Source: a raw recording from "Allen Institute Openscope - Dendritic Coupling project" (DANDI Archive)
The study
Awake head-fixed mice, free to run on a wheel, view habituated Gabor sequences or natural movies, later with pattern violations. A two-photon mesoscope images two depths at once to test whether coupling between apical dendrites and cell bodies depends on how well visual input matches predictions.

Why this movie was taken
It is one of many sessions, not chosen for its content, with movies in their habitual forward direction. Female mouse 641331 (Rbp4-Cre;Camk2a-tTA;Ai93, 160 days), lateromedial visual area. Layer 5 pyramidal neurons express GCaMP6f (brighter when calcium rises). Left: nominal 60 µm, aimed at apical dendrites; right: nominal 315 µm, aimed at cell bodies. A bright cell can ghost at the same spot in the other panel. 'Worms' 0.8-9.8 s, 'Touch of Evil' 10.8-19.8 and 20.8-29.8 s, 'flower' 30.8-39.6 s, with 1 s blanks. Running is intermittent, 0 to 68 cm/s in 2 s means. 135 frames, about 0.3 s apart, 0-39.56 s; 6.8 Hz raw, 2 frames averaged, then a 3-frame running mean, so brief events are blurred. Motion-corrected by the authors, not denoised; smoothed more on the right. Contrast is fixed but separate per panel. Scale not recorded.

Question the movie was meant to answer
Does fluorescence change at either depth during movies, blanks or running, and if so where and when?

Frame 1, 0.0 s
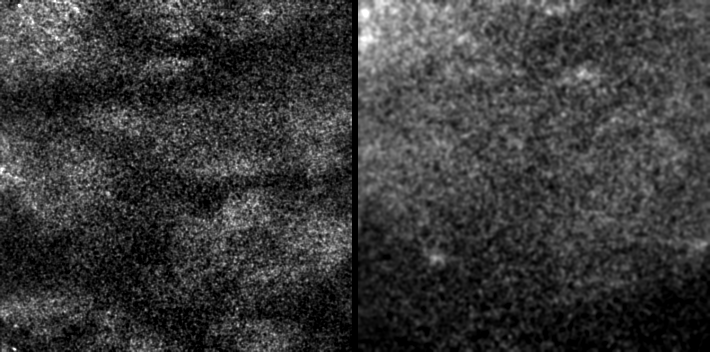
Layer 5 pyramidal neurons of this mouse's lateromedial visual area are being sampled at two levels. Their cell bodies lie deep, and each sends an apical dendrite up to branch into a tuft near the brain surface. In other work, feedback and other long-range inputs contact the tuft, while much sensory drive arrives lower on the cell. Spikes invading the dendrite, or local dendritic spikes, can link the two compartments. GCaMP6f reports the resulting calcium: firing opens voltage-gated channels, calcium enters, and the indicator brightens, then fades over hundreds of milliseconds. The recording asks whether films, blanks or running change calcium at either depth.

The film has not started, so this is the opening blank, and the population looks mostly quiet. The superficial plane shows patchy, diffuse fluorescence, probably from many fine unresolved tuft branches, divided by dark bands that are probably shadows of surface blood vessels. In the deeper plane, a few compact spots rise weakly above the haze, with a brighter patch at one corner; they may be cell bodies or thick dendrites cut across, since 315 µm is shallow for layer 5 somata. Nothing in the close-up stands out as a strongly active cell. One frame cannot separate resting indicator from ongoing activity.

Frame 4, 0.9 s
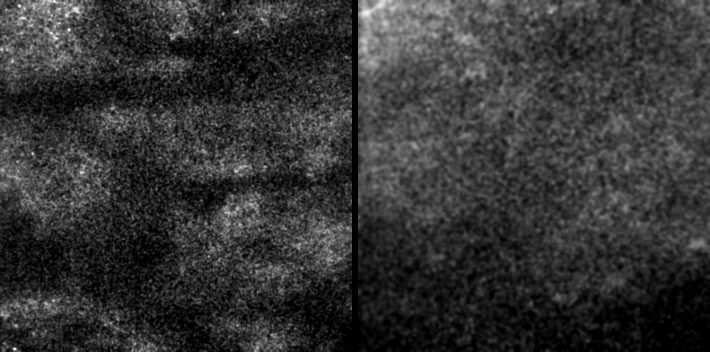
A few small structures in the deeper plane lose GCaMP6f signal during the opening blank. A spot in the upper middle and another toward the lower left are strong at the start and have nearly sunk into the haze by 0.6 to 0.9 s, while a bright point in the corner patch also fades. If these are somata or apical trunks, calcium may be falling after spikes before the recording began, as pumps clear it and the indicator unbinds. The running average stretches this decline, so the real drop may have taken half a second or less; a slight axial movement of the brain could also do that.

A neighbouring spot behaves differently: it rises to a peak at 0.6 s and then fades, a small event of its own within the blank, while one near the far edge persists. Such opposite courses suit separate neurons.

Fluorescence across the whole field also sinks by 6 to 9% of its displayed level between 0 and 0.6 s, at both depths alike. The superficial tuft plane otherwise keeps its patchy pattern. All these changes begin before the film's onset at 0.8 s, so the film did not trigger them.

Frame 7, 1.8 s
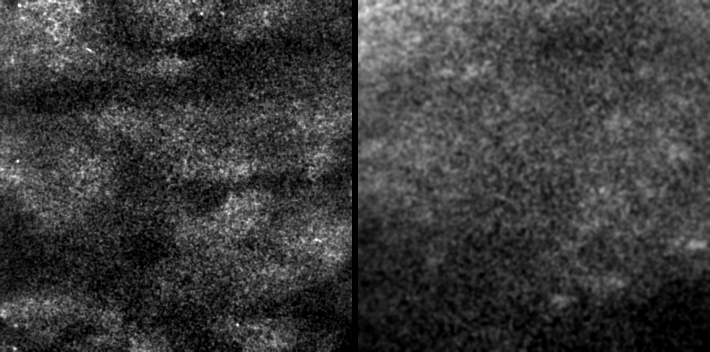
Fluorescence across the whole labelled population rises after the film begins, at both depths together. Between the end of the blank and 1.8 s the displayed level climbs by about 12% in the tuft plane and in the deeper plane, in nearly every part of the field. A diffuse visual response, carried by many unresolved layer 5 dendrites, would do this. However, the rise is almost as large in the dark areas as in the bright ones, so stray light from the screen or a change in arousal could contribute, and one onset cannot decide.

Against this rising haze, a few compact deep structures become clearer by 1.5 to 1.8 s: the spot near the far edge, another low in the field and a small cluster toward the bright corner. Part of their gain is simply the shared rise; the remainder may be spiking in a few cells, as sparse, feature-selective layer 5 responses would predict.

In the superficial plane, two short, bright streaks stand out at 1.8 s and could be active dendrite segments, but they need to persist to count as calcium events, and nothing yet pairs them with the deeper spots.

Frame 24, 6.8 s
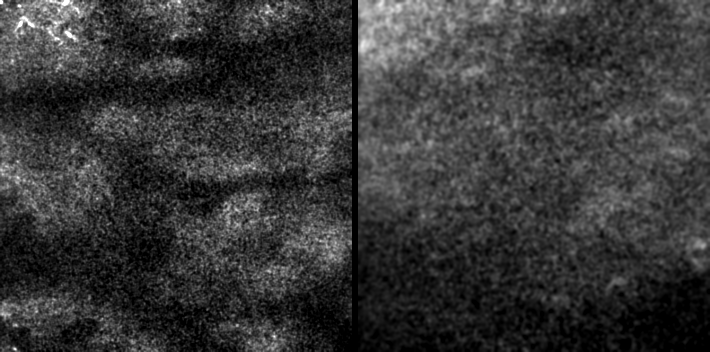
Individual branches in the superficial plane now show clear calcium events while the film runs. Two thin segments near the far edge brighten at 5.0 s, and the lower one is where one of the 1.8 s streaks appeared. That streak faded in between, so its return supports a real, recurrently active process. Both dim by 5.9 s, and by 6.8 s a branched set in the opposite corner shines instead. Such a sequence suits different neurons or tuft branches taking turns, through back-propagating spikes or local dendritic spikes. The thin section through the tuft cannot show whether whole trees are active.

In the deeper plane, two separate spots near the bright corner flare, one at 3.5 s and another at 5.0 s, the latter fading by 6.8 s as indicator signals do after spiking. The second coincides with the first tuft event, but nothing shows they share a cell. The far-edge deep spot lies close to the recurring segment, so ghosting could contribute there. With most of the field steady, activity looks sparse; film content, running or spontaneous firing could each drive it.

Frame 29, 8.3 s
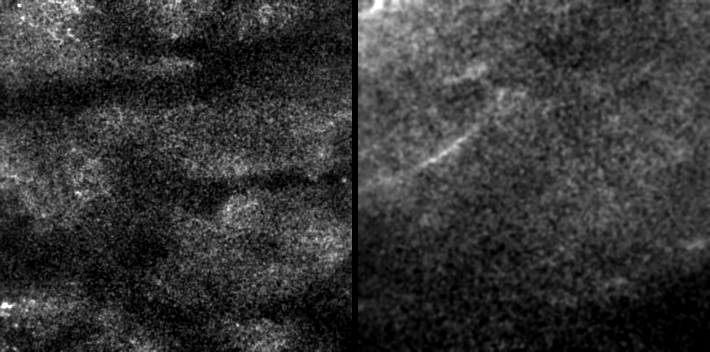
A long, thin process in the deeper plane now joins the activity, probably as calcium enters along a dendrite of a layer 5 neuron. It is faint at 7.7 s, clear by 8.0 s and brighter by 8.3 s, and its middle stands out first. Its visible length probably grows as weaker stretches clear the haze, since a back-propagating spike would cross it within one frame; the running average would also turn a sudden rise into such a ramp. This shows the deeper section samples dendrites as well as possible somata.

Patches above the process and at its upper end, and the bright corner, rise with it, so several neurons, or parts of one, may be active together. A focal shift remains possible, but the low spot dims meanwhile and the tuft plane's vessel pattern stays steady.

Among the tufts, the branched set fades by 7.4 to 8.0 s, and a small spot in another corner brightens from 7.7 s. No similar streak appears there, which argues against ghosting. The film runs throughout, so no trigger can be assigned.

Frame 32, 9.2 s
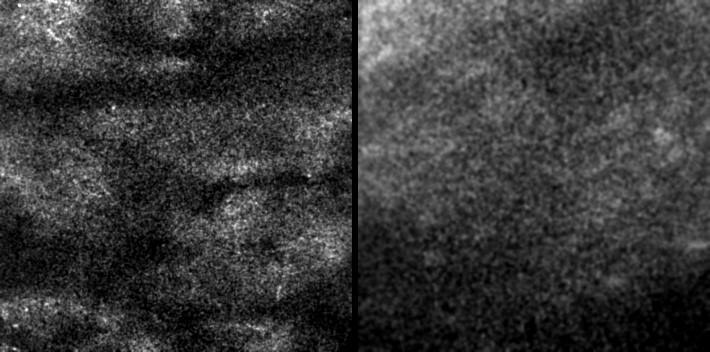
The deep process and its neighbours now lose their GCaMP6f signal together, as expected when calcium is pumped out after a burst of activity and the indicator unbinds. The thin dendrite-like process is slightly weaker at 8.6 s, faint at 8.9 s and almost lost in the haze by 9.2 s. The patches above it and at its upper end fade alongside, and the bright point in the corner is gone. A rise and fall spread over about 1.5 s suits a short calcium event, lengthened by the running average.

In the tuft plane, the small corner spot that had risen with the process also fades by 8.9 s, while thin branches in the opposite corner and near the lower edge become clearer. The two signals share their timing, but nothing shows that they share a cell.

Fading is not uniform: a new deep spot appears by 9.2 s, the far-edge spot persists, and the haze at both depths is rising slightly. The tuft plane stays as sharp and as still as before, so a large focus shift is unlikely, although a movement of a few micrometres could pass unseen. The film is still running, so its end cannot explain the decline.

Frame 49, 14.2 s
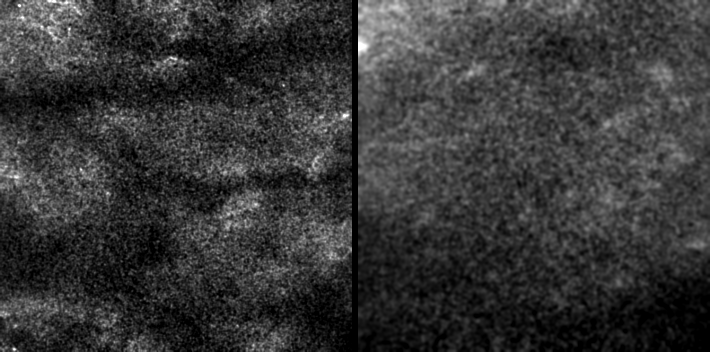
Separate layer 5 neurons, or their dendrites, appear to fire in turn across the blank and the start of the second film. In the deeper plane, the compact structure in the bright corner that flared at 5.0 s fires again at 10.0 s and is lost by 10.9 s, so it is a recurrently active cell or thick dendrite. Another at the nearby edge is bright at 10.9 to 11.8 s and gone by 12.4 s, perhaps through repeated spiking. Averaging spans the film's end and the next onset, so neither can be assigned to a stimulus. An oblong structure peaks at 12.4 s; another deep spot flares at 14.2 s, while the far-edge one fades.

Fluorescence across the whole field again dips late in the blank, to a minimum near 10.6 s, then climbs by about 10% at both depths by 11.5 s. It repeats the rise at the first onset, though stray light remains possible.

In the tuft plane, a small spot brightens at 10.9 and 12.4 s, then disappears. By 14.2 s thin segments brighten in several places, without matching deep spots, which argues against ghosting. The mouse is almost still then, so running does not drive them. Nothing yet pairs tuft with soma.

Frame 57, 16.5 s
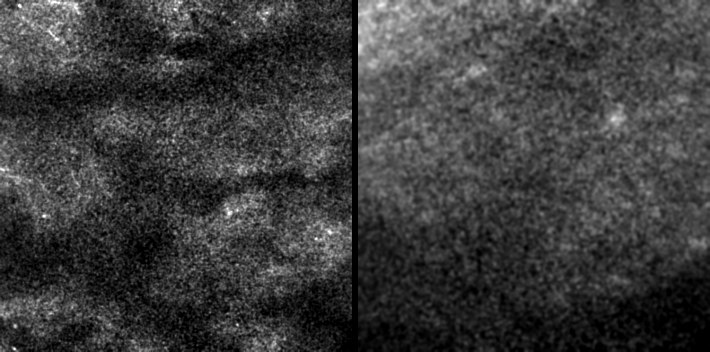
A compact structure in the deeper plane, a soma or a thick dendrite in cross-section, gains calcium midway through the second film, most likely from spiking. It is absent at 15.6 s, clear by 16.2 s and brighter at 16.5 s. It lies along a faint oblique process seen at 14.2 to 14.5 s, so both may belong to one neuron, though overlap is equally possible. The oblong structure fades around 15.1 s, then returns by 16.2 s, while the edge spot that flared at 14.2 s declines over about 1.5 s, as indicator signals do after firing.

The tuft segments lit at 14.2 s stay bright to 14.5 s and are lost by 14.8 to 15.1 s, a fast drop that suits thin dendrites clearing a brief calcium load. The tuft plane keeps its sharpness and position throughout, so these were probably real events and not a large focus shift.

Fluorescence across the field then climbs at both depths, by about 14% between 15.3 and 16.5 s, as running resumes at about 17 cm/s after four seconds of near stillness. A change of arousal could explain that, but a single bout cannot show it. The new deep spot has no tuft counterpart at the same place, which argues against ghosting.

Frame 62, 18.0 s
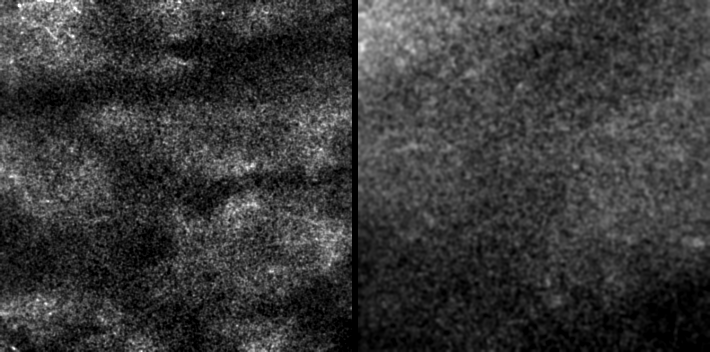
The layer 5 neuron or thick dendrite that became active at 16.2 s now returns towards rest. Its GCaMP6f signal holds through 16.8 s, drops at 17.1 s and is nearly lost by 17.7 s, a course that fits calcium clearance and indicator unbinding after a short burst of spikes. The oblong structure dims sooner, is only a faint streak at 17.1 s and then disappears, so the two need not share one event.

In the tuft plane, branches in one corner brighten from about 17.4 s, most clearly by 18.0 s, while the edge segment fades by 17.1 s and a cluster of points near the opposite edge dims after 17.4 s. Different dendrites are probably taking turns, since the tuft plane as a whole stays equally sharp.

The deeper plane is less certain. Its haze sinks by about 9% and its fine detail softens from 17.1 s while the tuft plane holds steady, so a small loss of focus there may hasten the fading. The deep bright corner does not brighten with the tufts above it, so ghosting adds nothing visible. The second film runs throughout, so neither its onset nor its end explains these changes.

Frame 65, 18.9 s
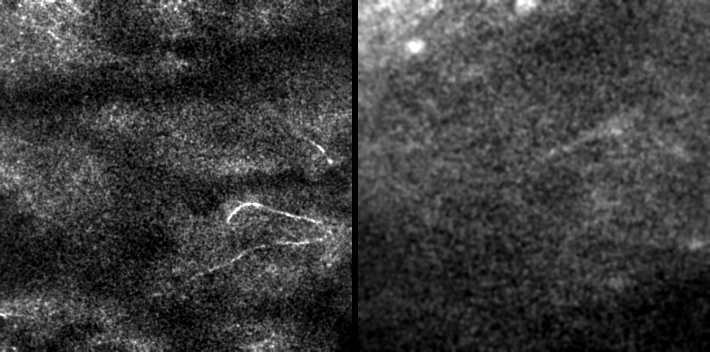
A large stretch of apical tuft now undergoes a strong calcium event, the clearest so far in the superficial plane. Two long branches that converge near the far edge are barely hinted at by 18.0 s, light up along most of their length by 18.3 s, peak near 18.6 s and stay bright through 18.9 s. Their near-simultaneous rise and apparent junction suggest one neuron's tuft, with calcium entering through back-propagating spikes, a dendritic spike, or both; the running average hides any spread. A shorter segment above them rises in step and may be a sister branch. In primary visual cortex, layer 5 tuft events usually do span the tuft, and branch-specific ones are rare (PMC6974354).

In the deeper plane, the compact structure in the bright corner that fired at 5.0 and 10.0 s fires again from 18.3 s, a faint oblique process emerges by 18.6 s, and another spot flares at the nearby edge at 18.9 s. None matches the tuft branches in place, which argues against ghosting. The corner structure fired before without these branches, so shared timing alone is weak evidence of one cell. The second film is still running.

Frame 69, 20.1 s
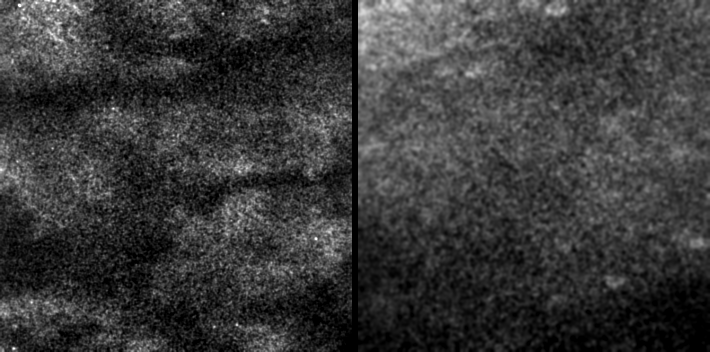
The active tuft branches now fall back to rest together, as calcium is pumped out and GCaMP6f unbinds. Both converging branches and the shorter segment above them dim by 19.2 s, and by 19.5 s only a few points remain near the apparent junction. Rising and falling in step strengthens the idea of one neuron's tuft. The tuft plane stays equally sharp as they fade, so clearance explains the loss better than defocus.

In the deeper plane, the oblique process fades by about 19.5 s, on nearly the tuft's schedule, but the compact corner structure declines more slowly, to 19.8 s. The edge structure stays bright through 19.5 s before dropping, so the deep signals do not share one time course. All these declines start before the film ends at 19.8 s, so the blank did not cause them. The diffuse signal across the field also begins to sink at both depths around the film's end.

By 20.1 s, a faint ring-like profile near that edge and a spot low in the field sharpen. The ring could be a soma with a dark nucleus, but a small change of focus in the deeper plane is as likely as new spiking.

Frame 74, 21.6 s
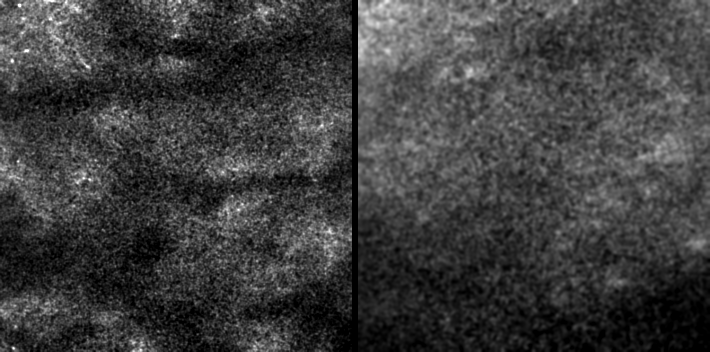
A layer 5 neuron, or a thick dendrite in cross-section, fires a clear calcium event as the blank gives way to the third film. Its compact body and the oblique process leading into it brighten together at 20.4 s, stay high through 20.7 to 21.0 s, dim by 21.3 s and are lost by 21.6 s, as expected for a short spike burst followed by calcium clearance. The first rise precedes the 20.8 s film onset, so spontaneous firing or a response to the previous film's end fits better than a response to the new one. The same spot peaked at 0.6 s, inside the opening blank, but stayed quiet in the blank at 9.8 s, so a link to blanks is only a hint. Running has fallen to about 4 cm/s. The tuft plane has no match at that spot, which argues against ghosting.

The whole field brightens again after this onset, more than after the first two: from its low at 20.7 s the haze gains about 17% at both depths by 21.6 s. A diffuse population response fits, though stray light or arousal could add to it. Within it, a cluster of points emerges in the tuft plane from 21.3 s, a thin corner segment by 21.6 s, and a diffuse deep patch near the far edge.

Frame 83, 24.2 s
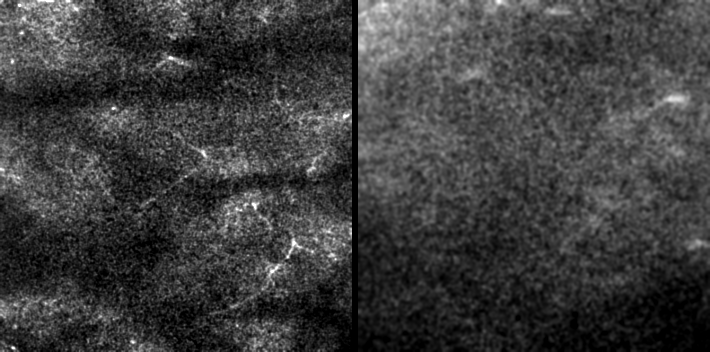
Several apical tufts, or separate parts of a few, now take up calcium almost together. At 23.6 s their branches are lost in the haze; by 24.2 s a forked branch near the far edge, thinner processes in mid-field and a short segment beside a vessel all shine. Back-propagating or dendritic spikes could do this. The tuft plane stays equally sharp, so focus alone is unlikely.

Deeper down, a compact structure with an oblique process fires twice: it rises from 21.8 s, peaks around 22.4 s, sinks low by 23.3 to 23.6 s, then returns by 23.9 to 24.2 s with the tufts. The patch below it joins only the first event, when the tuft plane shows little beyond one edge segment. In primary visual cortex, about 40% of layer 5 somatic events likewise fade before reaching the tuft (PMC6974354). No tuft matches its position, arguing against ghosting.

Both 24.2 s and 14.2 s fall 3.4 s into 'Touch of Evil', and some of the very same tuft segments light each time, including the short one beside the vessel and others near the far edge. Film content may therefore drive them, although the fork and mid-field processes join only now, and two repeats cannot exclude chance. The long branches active at 18.3 to 18.9 s are a separate set.

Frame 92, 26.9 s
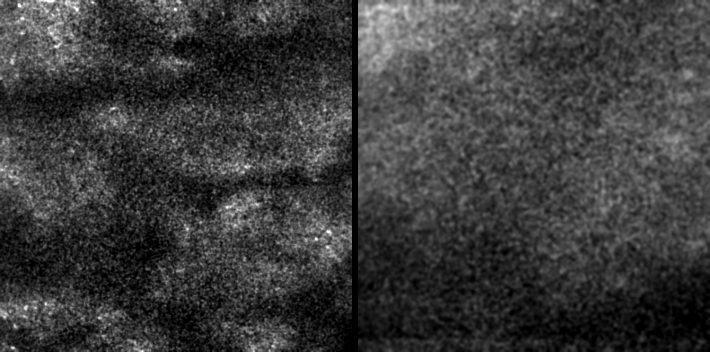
Active tufts fall silent quickly while some deep structures stay high, so calcium clears on different schedules at the two depths. The branches lit at 24.2 s are almost all lost by 24.8 s, with only the short segment beside a vessel lingering faintly. The deep compact structure fades gradually, still visible at 26.0 s and gone by 26.6 s, and its lower edge neighbour holds through 25.4 s before dimming. Thin dendrites can clear calcium faster, or the deep cells kept spiking, or these are simply different neurons.

A tuft spot near one edge is bright from about 25.4 to 26.0 s and then vanishes, and a thin process and faint deep patches appear only briefly at 26.0 s.

By 26.6 s nearly every deep structure is lost at once, the deep plane softens and a pale strip appears along its border, just as running rises to about 58 cm/s. Brain motion and defocus therefore probably add to the decay, although a patch near the far edge brightens at 26.9 s. The tuft fade roughly matches the first showing, but the deep event at 5.4 s into that clip does not visibly recur, which weakens film-locking for that cell; defocus arrives only afterwards.

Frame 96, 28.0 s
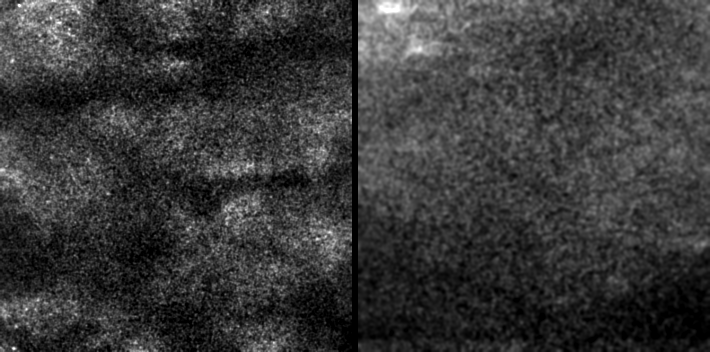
Two deep structures near the bright corner now take up calcium, ending a quiet spell of about a second. The deeper plane is almost featureless through 27.5 s apart from faint patches. A compact body at the top edge and a second one below it, with a short extension to the side, then emerge by 27.8 s and brighten further by 28.0 s. Somata or thick dendrites starting to spike would do this. The deep plane is still softened by motion, with the mouse running at about 67 cm/s, so their sharp rise through it argues for real activity.

In the tuft plane, bright points near the far edge and in the lower corner fade gradually, as calcium clearance would make them do. No tuft flares clearly at either deep position.

The rise comes about 7 s into the clip. The second body is the same corner structure that rose at about 7.5 s into the first showing, when running was only about 22 cm/s, so film-locking is possible and a simple effect of speed less so. However, it also fired at 5.0 and 10.0 s, outside this film, so chance overlap remains open.

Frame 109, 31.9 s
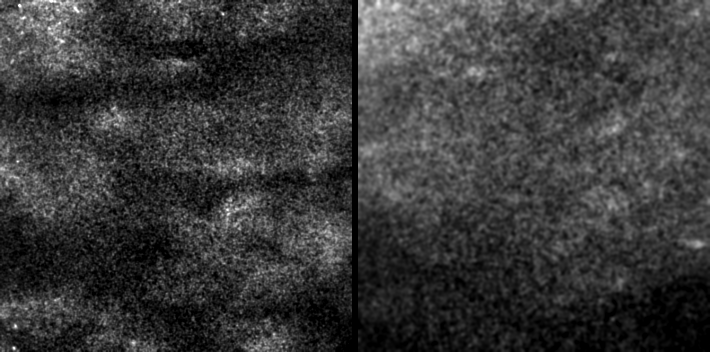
The two deep structures near the bright corner complete a strong calcium event, then the deep plane falls nearly quiet. Both are far brighter at 28.6 s, which confirms that the earlier rise was real activity, probably a sustained burst of spikes. They stay high at 29.2 s, dim by 29.8 s and are lost by 30.1 s. The fall coincides with the film's end at 29.8 s, but averaging spans it, so I cannot tie it to the blank. The corner structure was active at the same late stage of the first showing, which favours film-locking, although the edge signal came about a second later then. The tuft plane shows a faint rise at the edge structure's own position, which is probably a ghost.

One thin tuft branch near the edge brightens only at about 28.6 s; shared timing does not show a shared cell.

The diffuse signal sinks at both depths through the blank and recovers after 'flower' begins at 30.8 s, but this rise is the weakest of the four, about 8% in the deep plane and less in the tufts by 31.9 s. An elongated deep patch is clearer at 31.3 s, but was faintly present during the blank, and the far-edge spot simply persists, slightly brighter by 31.9 s.

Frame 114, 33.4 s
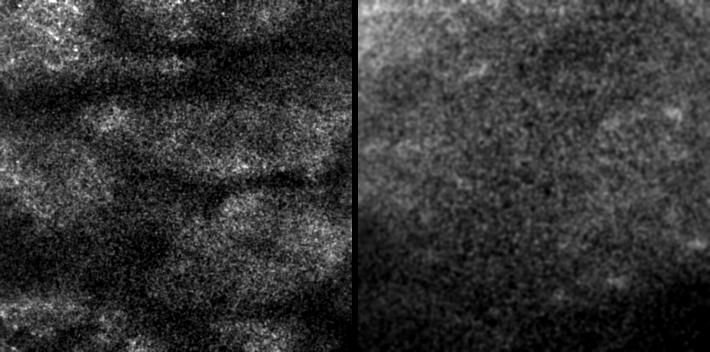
A single deep layer 5 structure, a soma or a thick dendrite in cross-section, fires a discrete calcium event about 1.5 s into 'flower'. It is not distinct at 31.9 s, appears by 32.5 s, stays bright through 32.8 to 33.1 s and has dimmed sharply by 33.4 s. Such a course fits a short spike burst followed by calcium clearance, and with its surroundings nearly flat, focus alone is unlikely. It lies close to the structure that fired at 22.4 and 24.2 s but is not the same one, so neighbouring profiles take separate turns. The tuft plane has no match there, which argues against ghosting. One showing of this film cannot separate a visual response from running or spontaneous firing.

Slower changes elsewhere are small. The low deep spot sharpens by 32.5 s, while the elongated patch weakens and the far-edge spot dims. Among the tufts, thin beaded branches in one corner become clearer by 33.1 s, as points in mid-field and a short segment beside a vessel fade. The diffuse signal at both depths also falls back after its onset rise. The corner dendrites therefore gain calcium against a sinking background, while the fading points may simply follow it.

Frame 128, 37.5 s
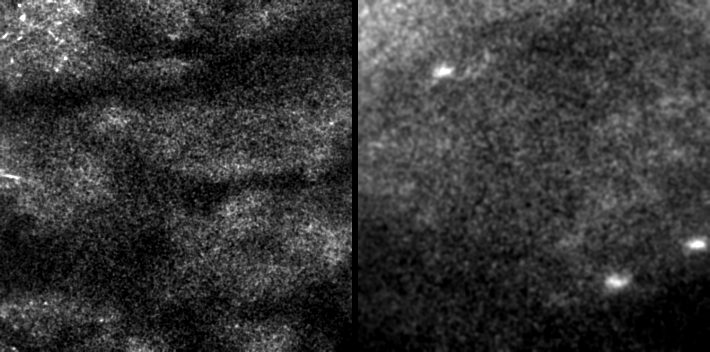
Three deep layer 5 structures, somata or thick dendrites in cross-section, now show strong calcium events within 'flower', at two separate times. The far-edge spot, faint through 34.8 s, flares by 35.4 s, holds its maximum from about 35.7 to 36.6 s and remains bright at 37.5 s. That plateau outlasts the usual decay after a short GCaMP6f event, so its neuron probably kept spiking. The low spot strengthens slightly by 36.9 s, then flares at 37.5 s together with a structure near the bright corner. The steady haze and staggered onsets make focus alone unlikely; both persistent spots, which I could not separate from focus changes before, are clearly active structures.

The far-edge event starts as a bout of fast running, about 68 cm/s, ends, and its plateau spans about two slow seconds, so speed does not set its level.

In the tuft plane, a small spot and thin branches near one edge appear at 34.8 s and are nearly lost by 35.4 s. Corner segments brighten by 36.9 s, and a thin edge process appears at 37.5 s with the later deep flares. The tuft plane also brightens weakly at the far-edge structure's own place, probably a ghost. The segments lie elsewhere, and shared timing does not prove shared cells.

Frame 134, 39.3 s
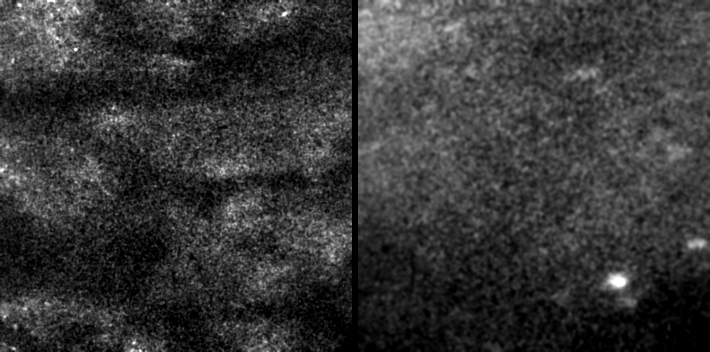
The three active deep structures now part ways, which points to separate neurons with their own firing. The low one keeps gaining calcium, rising from 37.5 s to a maximum around 38.4 to 38.7 s, and is still bright at 39.3 s. Its neuron probably kept spiking for part of that time, although the display may clip its peak. A faint patch just below it from 38.7 to 39.3 s is probably a displaced image of the same structure, since it comes from a single moment of brain motion near 39.0 s, while the mouse runs at about 64 cm/s. The structure near the bright corner holds through 38.1 s, then falls quickly and is lost by 39.0 s, while the far-edge one declines slowly as its long plateau ends. A focus shift would not readily give such opposite courses.

New activity starts at both depths by 39.3 s: a deep structure in the upper middle, at the place that faded at 0 s, and a small tuft spot near one edge. The thin tuft edge process lasts through 38.1 s and vanishes by 38.4 s, just as the corner structure begins to fade. The low structure leaves a weak matching brightening in the tuft plane, probably a ghost. 'Flower' is still running, so its end did not cause these declines.

